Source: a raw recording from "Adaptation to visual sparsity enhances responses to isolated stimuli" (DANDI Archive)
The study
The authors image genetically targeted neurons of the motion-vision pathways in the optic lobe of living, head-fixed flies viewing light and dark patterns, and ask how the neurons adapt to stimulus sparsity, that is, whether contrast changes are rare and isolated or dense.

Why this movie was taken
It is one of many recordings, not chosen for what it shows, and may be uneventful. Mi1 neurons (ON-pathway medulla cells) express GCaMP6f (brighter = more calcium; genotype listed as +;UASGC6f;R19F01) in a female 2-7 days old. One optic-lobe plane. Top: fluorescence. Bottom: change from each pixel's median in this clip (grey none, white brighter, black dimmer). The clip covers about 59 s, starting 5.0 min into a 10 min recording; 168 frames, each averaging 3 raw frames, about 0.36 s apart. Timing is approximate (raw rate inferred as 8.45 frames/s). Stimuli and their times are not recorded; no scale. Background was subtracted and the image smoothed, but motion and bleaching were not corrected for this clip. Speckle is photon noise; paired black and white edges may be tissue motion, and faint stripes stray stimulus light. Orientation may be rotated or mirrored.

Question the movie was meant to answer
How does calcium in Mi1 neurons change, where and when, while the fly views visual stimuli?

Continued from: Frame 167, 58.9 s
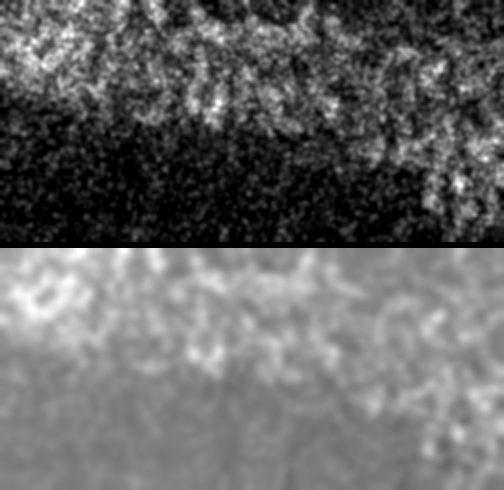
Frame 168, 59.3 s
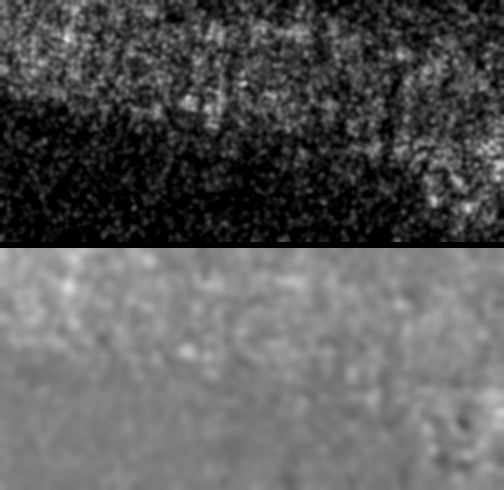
Mi1 cells clear much of the remaining calcium from the 58.6 s peak. The far flank's ring of arbors collapses within one frame interval to a diffuse rise with one compact spot near the ring's former edge, but it still stands at about twice its median. The strip between the middle and far flank keeps one inner-margin spot while its neighbour fades, and the middle sits at about one and a half times rest. The drive has probably ended, through renewed inhibition or a transient Mi1 response. About a quarter to a third of the peak rise is left in the far flank and middle when the clip ends, so the return to rest is not seen, and neither is any undershoot.

Arbors at the band's extreme end still hold a rise. In the cluster's tip, spots stay bright in raw fluorescence, but one place that was raised is now below median beside a surviving spot. That pairing fits displacement better than inhibition, and weakens the late drive I suggested there. A change of depth may also steepen the far flank's fall.

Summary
Mi1 cells carry ON signals in parallel, one per medulla column. From other work, brightening quiets glutamatergic L1 and, with GABAergic help, disinhibits Mi1 (PMC6845231); calcium then enters its arbors and GCaMP6f brightens.

For most of this minute Mi1 calcium stayed near rest, broken by local bouts and several band-wide rises. At 3.2 s most of the band rose, strongest from the far flank to the middle, with the end cluster peaking one frame later. Extreme-end arbors, a strip and then the far flank rose in turn at 17.0–19.5 s. The end cluster had bouts around 23–28, 38–40 and 42–43 s. A weaker rise at 32.7–34.4 s reached most of the band.

Broad rises were strongest late, at 49.3–50.8, 52.5 and 57.5–58.6 s, when most regions reached two to four times rest. Those at 3.2 and 52.5 s largely cleared within about a second; the last had not fully cleared when the clip ended. No band-wide undershoot appeared. This fits transient disinhibition followed by renewed inhibition or a transient Mi1 response, then calcium removal. Small shifts of the tissue, probably including depth, altered several events, especially in the cluster's tip, and stray light added to 33.7 s.

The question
The movie answers this partly. It shows where and when Mi1 calcium changed: locally in the end cluster (24.8, 39.4, 43.0 s) or in a strip and then the flank (17.8, 19.5 s), and across most of the band (3.2, 33.0, 50.8, 52.5, 57.5, 58.6 s). Rises took one to a few frames. The end cluster at 24.8 s, bright while most columns rested, is among the clearer local cases; at 52.9 s its patches outlasted most of the band's signal.

It does not show what triggered any event. Without stimulus times, visual responses cannot be separated from spontaneous activity, nor ON selectivity, response order or adaptation assessed. Uncorrected movement makes amplitudes and rapid falls unreliable.

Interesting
1. Band-wide Mi1 rises recur at 3.2, 33, 49–53 and 57.5–59 s, larger and more crowded late. Most of the clip's largest whole-band shifts fall within the broad events, including those at 3.6–3.9, 50.1–51.5 and 58.6–59.3 s, so the stimulus may have changed, the fly may have moved or become aroused, or both. I am fairly sure of the timing, unsure of the cause. Aligning the full recording to stimulus and walking records would test it.

2. The end cluster often acts apart from the far flank (24.8, 39.4, 43.0 s); between 5 and 48 s the signals of its tip and the flank were almost unrelated. These columns may see different contrast, or differ in drive. Confidence is moderate, because thin axons beyond the band tended to brighten with the tip, and the tip and axons were mostly dim from 50 to 57.5 s while other regions were raised, as a change of plane would produce. Receptive-field mapping with a calcium-insensitive red marker would separate these.

3. Arbors at both margins of the band sometimes brighten together, with connecting strands (57.5 s), while cluster patches outlast the strand between them (52.9 s). They may be one Mi1 cell's arbors in two layers, clearing calcium more slowly than the axon. Confidence is low. Sparse single-cell labelling and fast volumetric imaging would test this.

